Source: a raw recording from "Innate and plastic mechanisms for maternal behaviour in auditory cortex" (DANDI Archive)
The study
The authors image calcium in excitatory or inhibitory neurons of the auditory cortex of female mice while playing tones, pup distress calls, or calls made faster or slower. They ask how much of the cortex's sensitivity to pup calls is innate and how experience with pups and oxytocin shape it.

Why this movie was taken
NV32 (C57BL/6), a virgin female co-housed with a mother and litter, was imaged at several stages; this is 48 h after she first retrieved pups. Calls morphed in tempo (changed interval between syllables) were played; sound times are not stored, so no change can be tied to a sound. In vivo two-photon imaging of a calcium indicator (type not recorded) in excitatory neurons; a cell brightens as calcium rises with firing. One grey panel, 232 frames about 0.26 s apart, 0 to 59.14 s, an excerpt (raw frames 147-380 of 2020). Each frame is a running mean of 3 (0.8 s), which blurs fast onsets; lightly smoothed, fixed contrast, gamma 0.7, no motion or bleaching correction. Scale and orientation not recorded. The clip was not chosen for its content and may be uneventful.

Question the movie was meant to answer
Does calcium change in these neurons during playback of morphed calls, in which cells, when, and together or separately?

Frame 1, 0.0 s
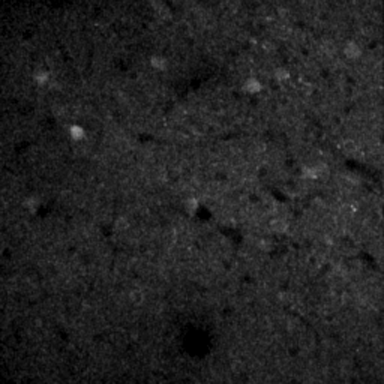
This is a living patch of auditory cortex in a virgin female mouse, 48 h after she first retrieved pups. Its excitatory neurons, probably in the upper layers, carry a calcium indicator. When such a neuron fires, calcium enters through voltage-gated channels in its soma and dendrites, and the indicator brightens, then fades over roughly a second or more as pumps clear the calcium. Between the somata lies neuropil, a felt of dendrites and axons whose diffuse glow pools many processes, while blood vessels carry no indicator and leave the dark streaks and round gaps. Calls with altered syllable intervals test how broadly these neurons accept call tempo, which maternal experience is thought to reshape.

At this moment the network looks mostly quiet: most somata barely rise above the neuropil. About half a dozen stand out, the brightest a compact, filled cell away from the larger vessels, with dimmer ones scattered elsewhere. A few faint cells appear as rings, as expected when the indicator is kept out of the nucleus. The filled cells may have indicator in the nucleus, through strong expression or poor health, or may simply be cut above or below it. One frame cannot separate recent firing from high resting fluorescence; only changes over time will.

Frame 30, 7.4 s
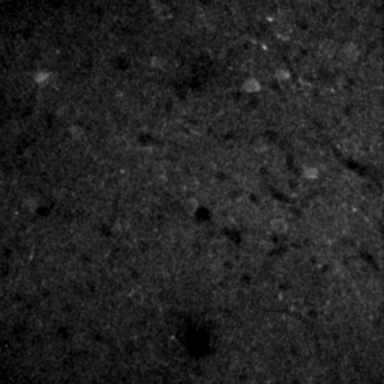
The brightest neuron was coming down from a bout of firing. Its soma dims steadily over the first 3 to 4 s and then stays only faintly above the neuropil, which answers the earlier doubt: most of its glow was calcium, not high resting fluorescence. Pumps and exchangers were probably clearing calcium after a burst that began before this excerpt, though tapering firing or a slow indicator could also stretch the fall. Neighbouring somata and vessels stay in place without a matching loss of signal, so a focus shift or bleaching is unlikely to explain it.

The network does not follow this cell. The neurons in the opposite upper part of the patch keep nearly the same brightness, consistent with stable baselines. Near them, small puncta brighten by 6 to 7 s, perhaps calcium in axonal boutons or cut dendrites, while nearby somata do not flare. Activity so far is sparse and separate, and none of it can be tied to a call.

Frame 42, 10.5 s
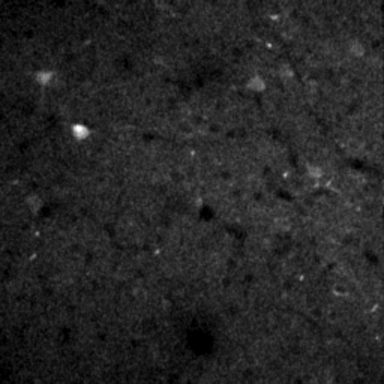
One excitatory neuron fires hard again. Its soma, barely above the neuropil at 7.4 s and probably the same cell that was decaying earlier, brightens from about 8 s, climbs steeply to 9.5 s and then holds. A rise over more than a second, followed by a plateau, suggests a sustained train of spikes loading calcium faster than pumps clear it, although the running mean and a slow indicator also stretch the climb. The surrounding tissue holds still during the rise, so movement does not explain it. The soma looks ring-like at 8.4 s, suggesting a largely nucleus-free indicator, and seems filled only as it brightens, which weakens the idea of poor health for this cell.

Across the patch, an upper soma doubles its signal between 7.4 and 8.7 s and has lost half of that rise by about 9.7 s, as a shorter burst would. Two nearby puncta climb over the same second and keep step with each other, probably one axon or dendrite crossing the plane twice; they stay bright until 10 s, so they need not belong to that soma. Between 10.0 and 10.5 s the tissue jumps sideways by nearly a third of a soma width, so puncta that appear or vanish then may reflect a changed plane.

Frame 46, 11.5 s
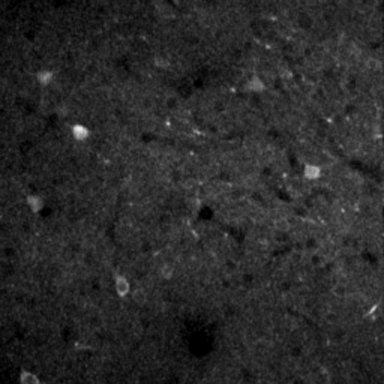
Activity spreads across the network just after the tissue moves. The sideways jump is over by 10.5 s and vessel profiles then change little, yet the neuropil brightens by roughly 10 to 20% in every quarter of the patch while the vessel lumens stay dark. Many axons and dendrites loading calcium together would do this; stray light would not spare the vessels. Two ring-shaped neurons low in the patch climb out of the neuropil from about 10.8 s and are still brightening at 11.5 s, although the plane has largely stopped shifting, and the squarish soma beside a vessel nearly doubles with its outline kept. Spike bursts are the better explanation for all three, though the jump may have altered the depth a little and may account for some replaced puncta.

The strongly active neuron stays bright, only slightly dimmer, so its calcium remains high. A body movement could both displace the cortex and accompany a change in its drive: in awake mice, brief whisking bouts come with whole-body twitches and are represented in a subset of auditory cortical neurons (PMC13326863). Neither movement nor sound is recorded here, so the trigger stays unknown.

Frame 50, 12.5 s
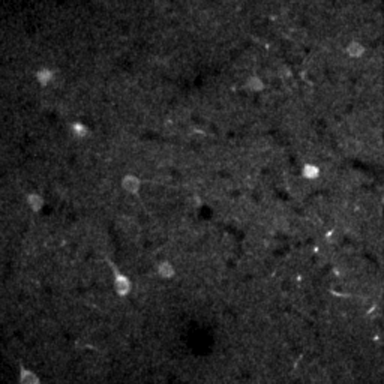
The spreading activity recruits more neurons while the tissue makes a second, smaller shift. The squarish soma nearly doubles again between 11.5 and 12.0 s, its ring fills in and a thin process shows briefly, as a spike burst would produce. The lower ring-shaped neuron keeps climbing to 12.5 s and shows a thick tapering process, probably a dendrite loaded by the same spikes. A soma near it and a round neuron with thin processes emerge, and these cells reach their highest levels between 12.0 and 12.5 s, up to a second after the neuropil peaked. Widely separated cells that rise over one to two seconds and crest together fit shared drive better than each happening to enter the plane.

Depth movement still contributes. From about 12 s the vessels match their earlier profiles less well, and the strongly active cell shrinks to an off-centre bright spot, probably its edge, so its dimming need not mean falling calcium. The upper soma that appears by 12.5 s and the replaced puncta and neurite segments are therefore uncertain.

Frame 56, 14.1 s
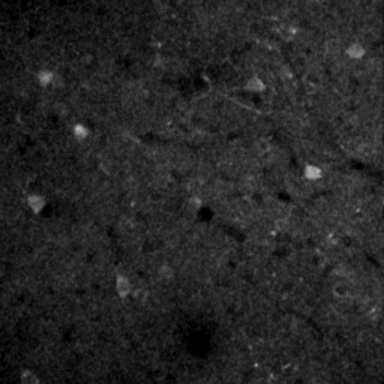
The neurons recruited a moment ago now clear their calcium side by side. The lower ring-shaped neuron, its neighbour and the round neuron with thin processes fall by half or more by about 14.1 s, and the neuropil dims with them. Half-times near 1.3 to 1.5 s for the first two fit clearance after a burst; half-decays of 1.8 s, with wide scatter, were reported for virally expressed GCaMP6s in behaving mice (PMC4177405), though this indicator is not named. The lower cell's dendrite fades with its soma, and the squarish soma dims with its outline kept.

Other cells load as these clear. The uppermost soma more than doubles from 12.3 s, peaks at 13.3 s and has lost half of that rise by 14.1 s, probably a second burst after the one near 8.7 s. The soma beside the left-hand vessel brightens to about 13.6 s and shows an angular outline with a short process, like a pyramidal cell, and a small ring beside the lower neuron brightens modestly. The tissue is furthest displaced near 13.3 s and then starts back, so these smaller rises are less certain. The return also explains why the strongly active neuron widens to a fuller profile.

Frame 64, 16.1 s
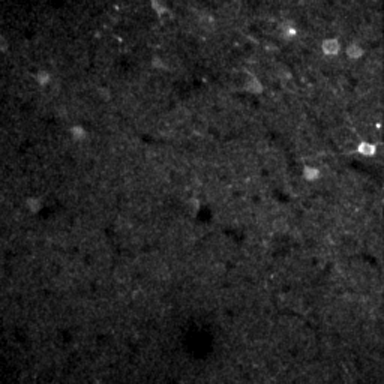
One ring-shaped neuron beside the right-hand vessel fires strongly as the tissue settles back. It rises about fivefold between 15.1 and 16.1 s and becomes the brightest cell, with thin dendrites spreading from its soma. By then the vessels again match their resting profiles, so a spike burst that fills soma and dendrites together is likelier than arrival in the plane, and the running mean would stretch a sudden burst into this ramp. The bright dot nearby may be a dendrite in cross-section.

It does not start alone. A square, nucleus-dark ring cell farther up more than doubles from 15.1 s, and a bright spot within a dim halo near the top climbs over the same second. Their common onset suggests shared input, though three cells could coincide by chance. The lower ring-shaped neurons fade into the neuropil by about 15 s, which completes their clearance.

The strongly active neuron keeps dimming. The squarish soma dims until about 15.5 s and regains some 40% by 16.1 s; renewed firing is likely, although its outline also becomes more angular as the plane returns.

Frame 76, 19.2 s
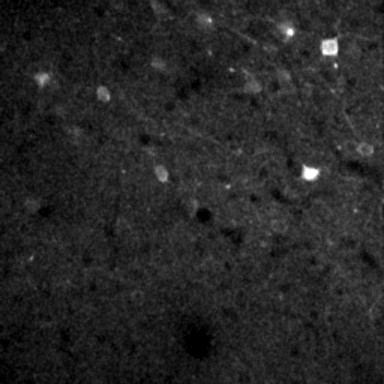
Excitatory neurons now load calcium partly in sequence and partly together. The ring-shaped cell beside the right-hand vessel falls from its peak to a faint ring between about 16.6 and 18.2 s, its dendrites fading too, as clearance after its burst predicts. As it falls, the angular soma nearby, probably the earlier squarish cell, rises steeply from 17.2 to 18.2 s, briefly shows a thin process and stays bright. Sustained spiking could hold it there, though slow clearance or display saturation could also flatten the top. The upper left soma brightens from 16.6 to 17.4 s and falls back. The square ring cell, moderately bright since 16 s, climbs steeply from about 18.4 s with its outline kept, the start of a stronger burst.

Over that same second two oval somata on the far side more than double, from 18.4 to 19.2 s. The tissue slides sideways by about a tenth of a soma width then, but vessel profiles hold, so firing explains them better than a new plane. The square cell and the ovals thus share an onset within the time resolution, while the ring and angular cells lead them by one to three seconds. Shared input is possible; timing alone cannot show that one cell drove another.

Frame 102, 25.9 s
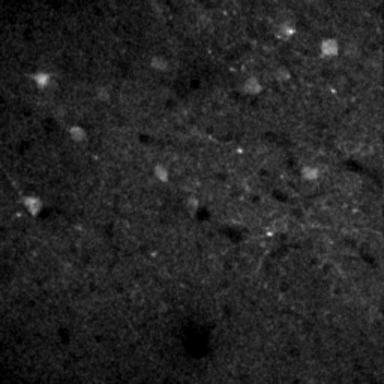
The square ring cell completes a long calcium transient while a group of far-side neurons fires in shared bouts. The square cell keeps brightening until about 22.3 s, its dark centre filling in, then fades within the same outline by 25.9 s. Several seconds of high signal suggest a prolonged spike train, followed by clearance. Meanwhile the angular soma falls over roughly 3 s and levels off while the square cell is still bright, so the two overlap but peak separately.

On the far side, the two ovals fall back by about 21.8 s and then brighten again together from about 22.0 s, joined by a smaller round soma beside the lower oval. The smaller soma and the upper oval peak near 22.8 s, the lower oval near 23.6 s, and all then fade. Vessels keep their profiles, so a joint burst explains this better than depth movement. The upper left soma brightens in repeated steps, highest near 24.1 s. From about 25.3 s the soma beside the left-hand vessel, with a probable dendrite, and the round neuron that was active at the start climb together, a further joint onset.

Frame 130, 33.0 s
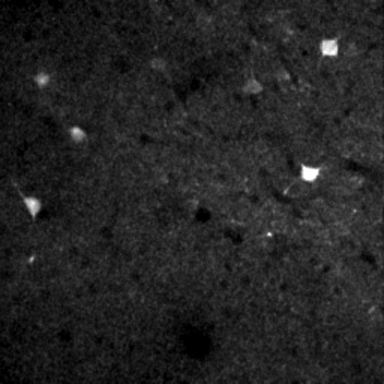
The angular excitatory neuron beside the right-hand vessel fires in three further bouts, peaking near 27.4, 30.2 and 33.0 s. The partial falls between them suggest that spiking slowed enough for pumps to gain ground before each new train. The last bout is the brightest, and its dendrites stand out at 33.0 s, probably because calcium rises there too.

The first bout is shared. The upper left and vessel-side pyramidal-like somata rise steeply in the same second, from 26.4 to 27.4 s, and the square ring cell follows within about half a second. After that they part. The square cell falls until about 30 s and then doubles by 31 s while the angular soma turns down. The round neuron doubles between 30.0 and 30.7 s, and the vessel-side cell rises again from 31.5 to 32.3 s. Opposite directions within steady outlines argue against movement.

On the far side, the upper left soma and its processes fade over several seconds and the oval sinks into the neuropil. Vessel profiles stay constant, so clearance explains these losses better than depth drift.

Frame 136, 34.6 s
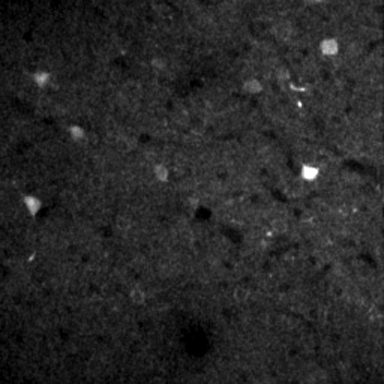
A thin neurite in the upper patch probably takes a rapid calcium load while the somata around it do not. A curved segment and a spot just below it, only traces at 33.0 s, brighten together by 33.5 s, stay bright from 33.8 to 34.3 s and dim slightly by 34.6 s. Their shared timing suggests one dendrite or axon crossing the plane at two points, filled by spikes from a cell body out of view. The ramp is about as long as the running mean, so the true onset may be abrupt. Vessels and nearby somata keep their profiles meanwhile, which favours calcium over a shift that happens to bring the process into view.

The square cell dims steadily within the same outline, as clearance would predict, while the angular soma stays very bright, so the two remain out of step. A faint low ring brightens slightly near 34 s. The central oval, scarcely visible at 34.3 s, about doubles by 34.6 s, probably the beginning of a burst.

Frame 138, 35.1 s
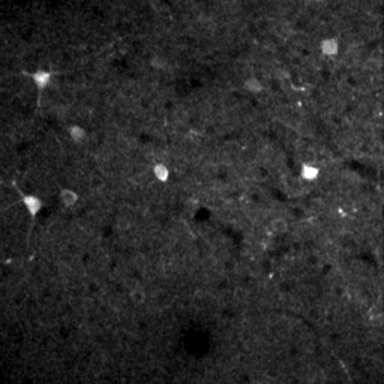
Much of the patch loads calcium together, the broadest joint activation so far. Within half a second the central oval neuron nearly triples its signal, the upper left and vessel-side pyramidal-like somata brighten steeply with several spreading dendrites each, and a nucleus-dark ring cell emerges between the vessel and the oval. The neuropil rises at the same time in all four quarters of the patch, by roughly 15 to 30% since 33.3 s, while vessel lumens stay dark and in place. A depth shift would not be expected to brighten every quarter within an almost unchanged vascular pattern. Shared synaptic drive is therefore the better reading, with the dendrites visible because their calcium has risen. A sound, a change in arousal or spontaneous network activity could supply that drive, and nothing here tells which.

The activation is not universal. The angular soma stays very bright without a further rise, the square cell barely changes, and the round soma has not yet brightened. The upper neurite fades, probably through clearance.

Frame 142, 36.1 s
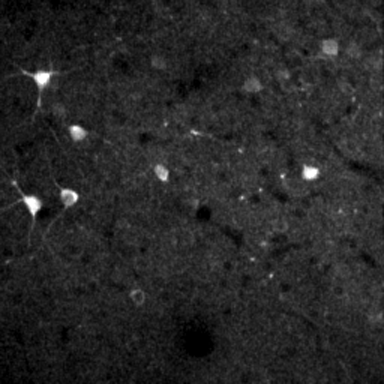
The joint activation passes its peak and recruits its later members. The neuropil is brightest near 35.3 s and falls by 36.1 s, while the nucleus-dark ring neuron near the left-hand vessel brightens at every step, more than doubling within the same outline as a dendrite becomes distinct at each end. A spike train that invades the dendrites would do this. The round soma starts later, from about 35.3 s, and doubles by 36.1 s, and a separate ring cell lower down begins to brighten at the end. The upper left and vessel-side pyramidal-like neurons climb close to display saturation, so the top of their rise is hidden.

The central oval neuron, among the first to rise, is already dimming from about 35.3 s as its thin process fades, so it probably fired only a short burst and is clearing calcium. Onsets spread over about a second suggest shared drive that reaches these cells with different delays or strengths. Vessels and resting somata hold their places, so movement is an unlikely cause. The upper neurite fades almost away, and the angular soma remains very bright.

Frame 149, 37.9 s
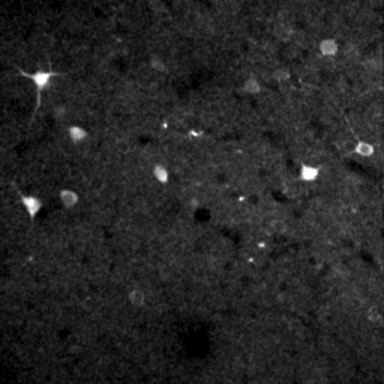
The ring-shaped excitatory neuron beside the right-hand vessel, the cell that peaked near 16 s, fires again. It is scarcely distinguishable at 37.1 s, then rises about fourfold by 37.9 s around a dark nucleus, with a long thin dendrite. It sits in the same place as before and the vessels keep their profiles, so spikes that load soma and dendrite together explain this better than arrival in the plane; the running mean makes the onset look gradual.

It has company. The central oval dims until about 36.9 s and then nearly doubles by 37.6 s, the angular soma dips and regains its brightness over the same second, and the square cell brightens briefly and modestly. Partly shared input is possible, but these cells are so often active that chance overlap cannot be excluded.

On the far side, the left nucleus-dark ring neuron loses half its signal in under 2 s and both dendrites by about 37.4 s, and its vessel-side neighbour dims as well, as clearance after the joint activation predicts. The lower ring cell peaks near 36.6 s and fades, a small separate transient.

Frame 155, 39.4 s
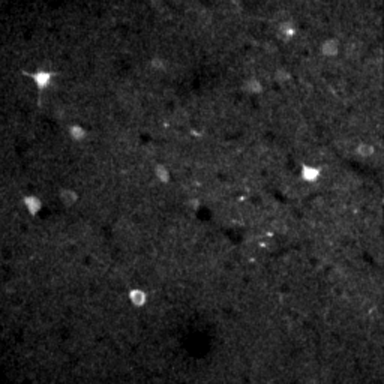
A ring-shaped excitatory neuron low in the patch fires, giving one of the clearest calcium rises so far. Its soma is already visible as a faint, nucleus-dark ring at 37.9 and 38.1 s, then brightens sharply from 38.4 s within nearly the same outline and holds through 39.4 s. Three steps to the top is what the running mean would make of an abrupt spike burst. A long thin dendrite joins it by 38.7 s and is almost gone by 39.4 s while the soma stays bright, as expected if thin processes clear calcium faster than somata.

The ring neuron beside the right-hand vessel fades meanwhile to a dim but recognisable ring, losing its dendrite by about 38.7 s, as clearance after its burst predicts. The central oval and left ring neuron dim together with the vessel-side pyramidal-like cell, probably because all are still clearing calcium. An upper bright spot within a dim halo climbs about threefold from 38.1 s, probably a process or the edge of an active soma just outside the plane. The angular soma stays very bright.

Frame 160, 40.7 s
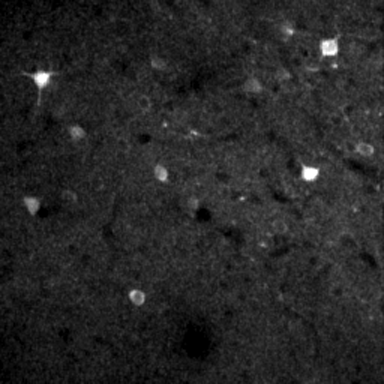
The square ring neuron fires again, at least its fourth clear calcium rise. Its soma is dim at 39.4 s, brightens by 39.9 s, rises steeply at 40.2 s and levels off by 40.5 to 40.7 s within the same square outline, with the rim brighter than the nucleus. An abrupt spike burst, spread over three steps by the running mean, would look like this. A thin process at its upper corner, and a short curved segment and a spot just below it, brighten alongside. The process is probably its own dendrite. The spot is less certain, because it also lit near 17 s, before the cell's first strong burst.

The central oval recovers over the same second and the neuropil begins to brighten, so some drive may be shared. Faint resting rings stand out elsewhere, while lower puncta fade. Vessel profiles hold, so movement cannot easily explain so large a rise in a soma that was already visible.

The low ring neuron dims with its outline kept, consistent with clearance. The angular soma stays high, so the two neighbours now overlap, but its display is saturated and could hide any joint onset.

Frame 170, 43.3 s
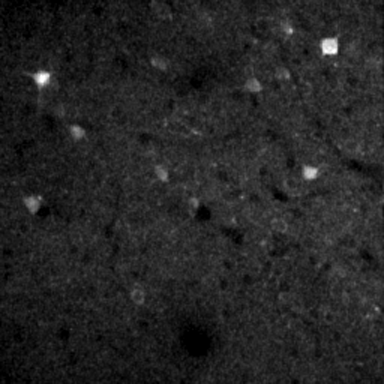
Several neurons that had been loaded with calcium now clear it, while the square ring neuron stays high. The low ring neuron falls steadily from 40.7 s to a faint, nucleus-dark ring by about 42.5 s within the same outline. This completes the transient that began near 38.4 s and strengthens the burst reading. The angular soma drops out of display saturation from about 42.0 s and halves in under 2 s, its process gone, probably because spiking slowed enough for pumps and exchangers to gain ground.

The square cell peaks near 41.7 s and remains bright through 43.3 s with its centre filled in, so its firing probably continued after the onset, though slow clearance could prolong the plateau. The curved segment nearby fades by about 41.5 s. The spot beneath shows a second small peak near 42.2 s before fading, a course the soma does not share, so it may belong to another neuron.

The neuropil rises slightly to about 41.2 s and falls again. The upper left soma dims with its processes, and the oval and the vessel-side cell decline too. With vessels unchanged, calcium clearance after overlapping bouts is the likely cause, rather than a shared silencing signal.

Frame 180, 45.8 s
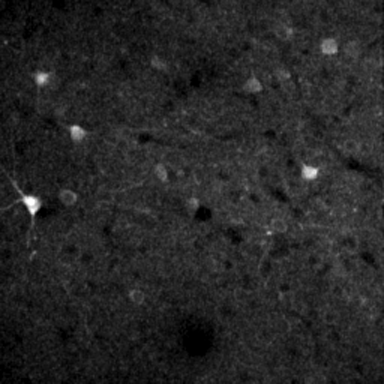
The pyramidal neuron beside the left-hand vessel fires a strong burst, loading its soma and dendrites with calcium. Its soma is dim but plainly visible until 44.5 s, then brightens steeply from 45.1 to 45.8 s and becomes the brightest cell, while a descending dendrite and then two outward-spreading ones stand out. Spikes spreading back into the dendrites would do this.

Neighbours join within about half a second. The nucleus-dark ring cell beside it rises about threefold from 45.1 s, and the round soma above it has doubled by 45.8 s. The neuropil brightens by about a tenth and long thin neurites stand out across the patch, while the vessels keep their profiles. A smaller joint activation therefore fits better than depth drift.

The square ring neuron dims steadily within its outline, as clearance after its long burst predicts. The angular soma turns up earlier, from about 44.3 s, and holds, probably through renewed spiking. The upper left soma declines slowly, so not every neuron takes part.

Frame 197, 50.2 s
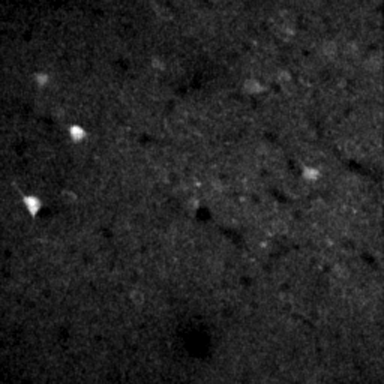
The round neuron above the vessel-side pyramidal cell fires strongly and for several seconds. Its soma brightens through 46.6 s, reaches a high level by about 47.4 to 48.1 s, holds to 49.4 s and eases slightly by 50.2 s, all within nearly the same outline. It loads about half a second after the pyramidal neuron and then overlaps with it; shared input or separate bursts could both do this, and neither shows that one drove the other. The left nucleus-dark ring, which rose with them, peaks by 46.6 s and clears, so the three share an onset but not a duration.

The pyramidal soma stays near display saturation until about 49.4 s, so continued spiking and slow clearance cannot be told apart. Its side and descending dendrites fade well before the soma, as expected if thin processes clear calcium faster.

The low ring neuron gives a brief, smaller transient near 48.9 s. The square ring neuron sinks almost into the neuropil by about 48.6 s, completing its clearance. The angular soma dims, recovers slightly near 49.4 s as nearby puncta appear, then dims again, so renewed firing there is uncertain.

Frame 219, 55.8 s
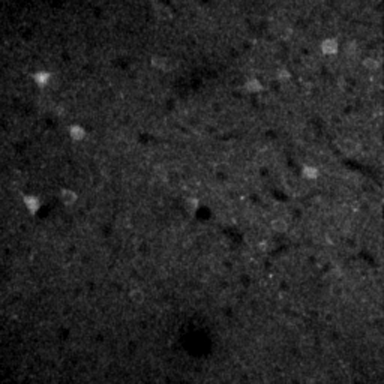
Three well-separated excitatory neurons load calcium close together while two others are clearing it. The upper left pyramidal-like soma, the angular soma and the low ring neuron all brighten by 51.2 s and are high at 52.0 s; the low ring is nearly back to a faint outline by 53.0 s. The vessel-side and round neurons pause in their decline over the same second. Shared input could explain this, but the neuropil scarcely rises, unlike in the broad activation at 35 s, so any common drive is narrower. The square ring neuron follows more slowly, visible by 52.0 s and brightest near 54.0 to 54.8 s. The upper left cell's side and descending dendrites brighten with its soma, as firing would predict.

The round neuron and the vessel-side pyramidal neuron otherwise dim over 5 s and remain recognisable throughout. Their long parallel fall suggests clearance with tapering spikes; rises elsewhere argue against bleaching. The left nucleus-dark ring brightens modestly near 54.5 s and is rising again by 55.8 s, small transients rather than a change of plane, since the vessels hold their profiles.

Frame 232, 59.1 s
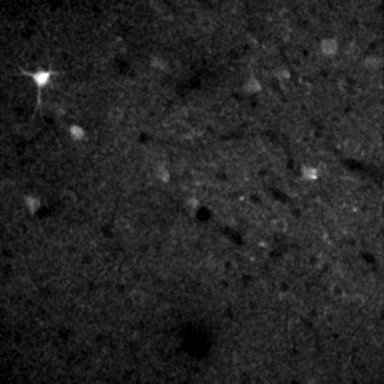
The upper left pyramidal neuron closes the excerpt with a strong burst, just after its round neighbour fires again. The round soma begins to recover by 55.8 s, climbs steeply to a peak near 56.8 s and then declines within the same outline: a short spike train that interrupted its clearance. The left nucleus-dark ring makes a smaller rise to about 56.3 s and fades, so these neighbours share an onset. The upper left soma follows half a second or more later: it climbs from about 56.8 s, nears its plateau by 57.6 s and stays there, with side and descending dendrites bright by 57.3 s, as sustained spiking that invades the dendrites would produce.

The vessel-side pyramidal neuron interrupts its decline with a slight rise near 57 s and then dims. The square ring neuron keeps fading, and the central oval brightens briefly near 57 s. The angular soma brightens unevenly from about 57.6 s, so firing there is uncertain. To the end, neurons fire in overlapping bouts, some shared among a few cells and others solitary, with no demonstrable link to the calls.

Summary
Excitatory neurons in auditory cortex load calcium when they spike, and pumps and exchangers clear it when firing slows. Here a sparse set of neurons did this in overlapping bouts, some solitary and some shared. The round neuron was clearing calcium at 0 s and fired again near 8 to 9.5 s. At 10.0 to 10.5 s the tissue jumped sideways by nearly a third of a soma width; the neuropil then brightened to 11.5 s and several otherwise dim neurons rose and cleared by about 15 s. The angular neuron rose at 17 to 18 s, the square neuron peaked near 22.3 s, and far-side oval neurons fired together at 18.4 and 22 s. The upper left, vessel-side and angular neurons rose together at 26.4 s. The broadest activation, at 34.3 to 36 s, recruited the oval, upper left, vessel-side, left ring and round neurons as the neuropil brightened. The low ring neuron fired at 38.4 s, the square one at 40 s, the vessel-side, left ring and round neurons at 45 to 46 s, three separate somata near 51 s, and the upper left neuron from 56.8 s. Vessel profiles match closely from about 16 s onward, so changes after that are mostly calcium rather than drift.

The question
Partly answered. Calcium clearly changes in many individual excitatory neurons: besides the square, angular, round, low ring, vessel-side and upper left cells, the ovals, the left ring and the ring beside the right-hand vessel rise several-fold in fixed positions and mostly clear with half-times near 1 to 2 s. Activity is both separate and joint. At 35 s several neurons and the neuropil in all four quarters of the patch rise within about a second, with the vessels still and dark. Cell timing alone is weaker evidence: up to five of 19 followed sites rise at once, and shuffling their timings reaches five in about one case in six. A similar rise at 11 to 12 s coincides with tissue motion, so its size is less certain, especially from 12 to 14 s when some depth shift is likely. Whether any rise was evoked by morphed calls, or depended on tempo, is not answered: sound times are missing, and there is no silent period or repeated trial to compare.

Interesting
1. The angular neuron stays near display saturation for about 9 s (33 to 42 s), but it dips near 36.9 and 40.2 s, recovers within about a second, and halves in under 2 s once it finally falls. Repeated spike trains are therefore likelier than a slow indicator or poor calcium buffering. I am moderately sure. Cell-attached recording during imaging, with unclipped raw traces, would test it.

2. The upper left pyramidal neuron shows side and descending dendrites when its soma is very bright, at 35 to 42 s and from 57.3 s, but little of them at 0 or 34.6 s in a similar plane. Spikes probably invade the dendrites, although dendritic spikes are possible. I am moderately sure. A calcium-insensitive structural dye and fast line scans would test it.

3. The network activates broadly at least once without marked tissue movement (35 s) and once just after it (11 s). A call, an arousal change or spontaneous network activity could drive either; in awake mice whisking bouts come with body twitches and are represented in a subset of auditory cortical neurons (PMC13326863). That the 35 s rise is real activity is fairly certain; its trigger is unknown. Repeated trials with sound, pupil and movement records would decide.

